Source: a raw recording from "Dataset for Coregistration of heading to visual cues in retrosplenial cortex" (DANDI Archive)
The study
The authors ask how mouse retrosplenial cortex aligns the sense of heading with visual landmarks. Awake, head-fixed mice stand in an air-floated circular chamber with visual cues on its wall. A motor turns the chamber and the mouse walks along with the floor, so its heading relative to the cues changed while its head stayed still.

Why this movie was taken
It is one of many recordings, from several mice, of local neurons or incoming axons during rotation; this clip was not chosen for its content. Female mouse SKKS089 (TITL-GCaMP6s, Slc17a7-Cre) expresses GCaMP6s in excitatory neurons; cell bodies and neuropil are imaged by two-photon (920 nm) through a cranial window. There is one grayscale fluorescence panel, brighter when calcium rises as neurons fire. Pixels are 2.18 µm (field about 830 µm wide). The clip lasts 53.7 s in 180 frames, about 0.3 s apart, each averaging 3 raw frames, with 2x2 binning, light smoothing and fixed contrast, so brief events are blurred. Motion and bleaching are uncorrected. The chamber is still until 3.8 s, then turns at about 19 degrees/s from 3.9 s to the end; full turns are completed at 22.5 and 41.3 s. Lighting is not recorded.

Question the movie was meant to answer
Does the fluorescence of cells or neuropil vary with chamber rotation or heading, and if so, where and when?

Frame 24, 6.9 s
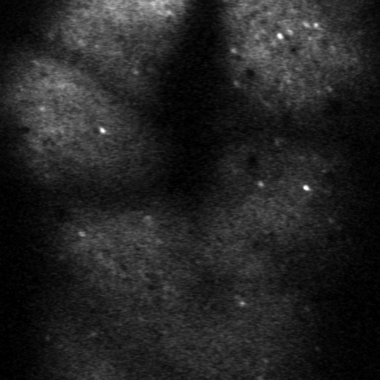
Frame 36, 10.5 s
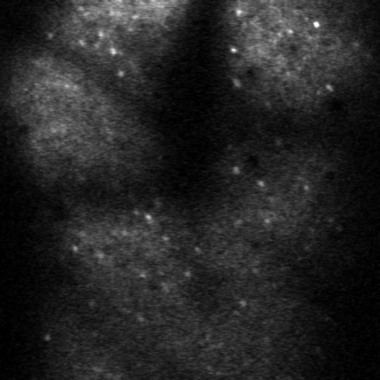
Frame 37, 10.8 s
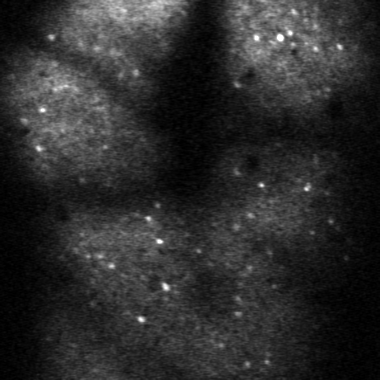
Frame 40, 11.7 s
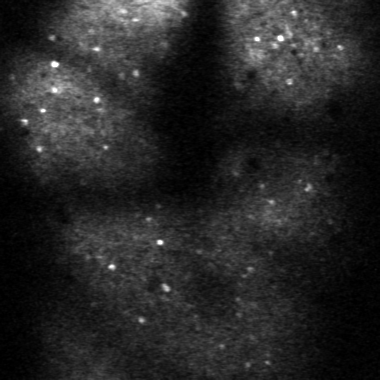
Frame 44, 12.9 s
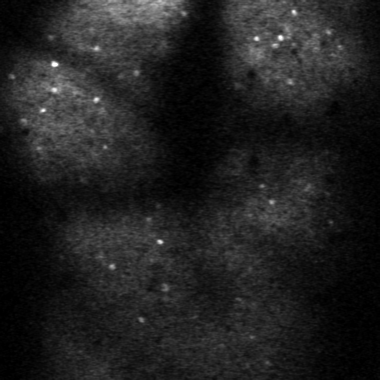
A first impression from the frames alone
One neuron is bright in the lulls and dim while most of the field surges. Seen in frames: this soma is bright at 4.5-9.0, 16.8, 22.8-28.8, 41.4-43.8, 48.9 and 53.7 s, mostly between surges. It is dim or indistinct in the body of the surges (11.7-12.0, 19.2-20.7, 31.2-32.1, 44.4-44.7 and 51.6 s), when many other cells and the neuropil are bright or have just been so. It is not bright in every lull (weak at 33.6-36.6 s). Inference: it may be suppressed, perhaps through local inhibition, when the shared drive arrives, making it an opposite-sign member of the network. The notes describe surges as recruitment only. The abrupt losses at 10.2 and 29.4 s are partly displacement, so the persisting dimness after the plane returns is the useful evidence.

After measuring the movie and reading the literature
One neuron dims after big surges, not reliably
In this clip one mouse brain cell is dimmer after all five big bursts of shared activity, but in a second recording of the same patch it was brighter at the peak of all five bursts and only slightly dimmer after four, so it is not shown to be a fixed opposite-sign cell.

The reader proposed that one bright excitatory soma is suppressed, perhaps by local inhibition, when shared activity sweeps the field. Tests that would settle cause (a static red label, a behaviour record, interneuron recording or block) do not exist here, so inhibition is untested.

What is seen. After each of the five largest surges in this clip the soma is dimmer 1.2-2.4 s later than before (mean -92 grey levels, circular-shift p=0.006), more than at level-matched times without surges; only 2 of 420 sites fall more. The three smaller surges show no comparable fall. At surge peak it is dimmer in 4 of 5 (p=0.06). Its simultaneous coupling to the field is nil (r -0.09); the relation appears only about 1.2 s late (r -0.42). It is also dim in long lulls, so "bright in lulls, dim in surges" is only partly right. A surge-active neighbour 11 µm away confuses the eye but is not the cause.

Could the image have produced it? In part. Surges come with displacement, and image correlation collapses at 10.2, 18.0 and 29.4 s. Motion and depth proxies explain 49% of the trace and remove the lagged coupling, though they may absorb real activity. Yet fixed local structure agrees between a dim and a bright window (0.94), so depth is not everything. Frame averaging (0.3 s) blurs onsets but cannot make falls lasting seconds; clipping hides only extra brightness. The clip holds just five large surges, and the cell was chosen by eye.

The key test is rec_16005541, the same field. There the soma is brighter at peak in 5 of 5 surges (p=0.04) and is plainly lit, contrary to an opposite-sign cell. Against my reading, it falls slightly after 4 of 5 surges (mean over five -5, p=0.33), in the same direction as the main clip, and post-surge changes across all sites correlate 0.49 between clips. The cell is also dimmer there, which weakens the test. A true late reduction in firing therefore stays open, at about 27%.

Inference. Most likely this neuron has slow bouts, several ending near movement-linked surges, with displacement adding sharp losses. Heading matched on laps 1 and 2 (0.68) but failed on lap 3 and in the second clip. I claim this for one cell in two clips of one mouse, no wider.

In print. The source passages found do not discuss it. Retrosplenial excitatory neurons suppressed by locomotion are known (17.1%, PMC7438634), as are neurons depressed after fidgets in visual cortex (21.3%, PMC9512619). Even if real, it would be an ordinary case; nothing new is established.

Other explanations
1. True reduction of firing after large movement-linked surges (the published "depressed" type), mechanism unknown: about 27%. For: 5 of 5 large surges, p=0.006, rank 3 of 420; partial r given heading -0.40, p=0.018; weak same-direction fall in 4 of 5 in the second clip. Against: p=0.33 there and rank 139 of 420; brighter at peak 5 of 5; 0 of 3 small surges; residual coupling -0.07 to about 0 once motion/depth proxies are removed, though those proxies may carry real activity.
2. Axial displacement as main cause: about 13% (near certain contributor at 10.2, 18.0, 29.4 s). For: proxies explain 49% of the trace (circular 95% limit 36%) and 60% in the second clip (no null run); local structure 20.4-21.9 against 4.8-9.3 s only 0.71. Against: local structure agrees for dim 12.6-15.9 and bright 16.5-17.1 s (0.94), and dim 33-36 and bright 22.5-28.5 s (0.95).
3. Heading tuning: about 10%. For: laps 1 and 2 correlate 0.68 (95th percentile of cells 0.41); R2 0.39 against surge 0.17. Against: vector length p=0.07; lap 3 0.07 and -0.09; tuning across clips -0.66.
4. Neighbour merging: rejected as cause, but it confuses the eye.

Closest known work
Nearest: PMC7438634 (opened, passages), two-photon imaging of mouse retrosplenial CaMKII neurons: 17.1% significantly negatively correlated with run speed in darkness, some reliably suppressed by locomotion beside opposite neighbours. Same: area, cell class, movement. Differs: running measured, many cells, modulation stable over weeks. Left as new here: nothing established.
PMC9512619 (opened, passages): spontaneous fidgets in visual cortex; 21.3% of neurons "depressed" afterwards. Same: brief movement events with a decreasing class. Differs: area; behaviour filmed.
PMC11136495 (opened, passages): neurons negatively correlated with walking, whisking or pupil in every imaged cortical region.
PMC6450901 (opened, passages): soloists and choristers in rat motor cortex.
PMC7318612 (abstract only): axial motion artefacts in behaving mice; corrected with a reference channel.

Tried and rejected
Lag-0 anticorrelation: absent. Neighbour contamination: rejected by demixing. Heading tuning: fails on lap 3 and in the second clip. Simple deconvolution (tau 1.2 s): correlation with field -0.02 at lag 0, -0.28 at 0.3 s, -0.35 at 0.6 s (no significance test); this favours reduced firing after surges in this clip. Other cells: coupling below -0.2 at 1.2 s lag in both same-field clips for 8 of 420 sites, 2.9 expected; coupling correlates 0.40 across clips. The same measure thus finds repeating negative sites, and this soma is not one of them; slow decay or motion was not excluded for those eight.

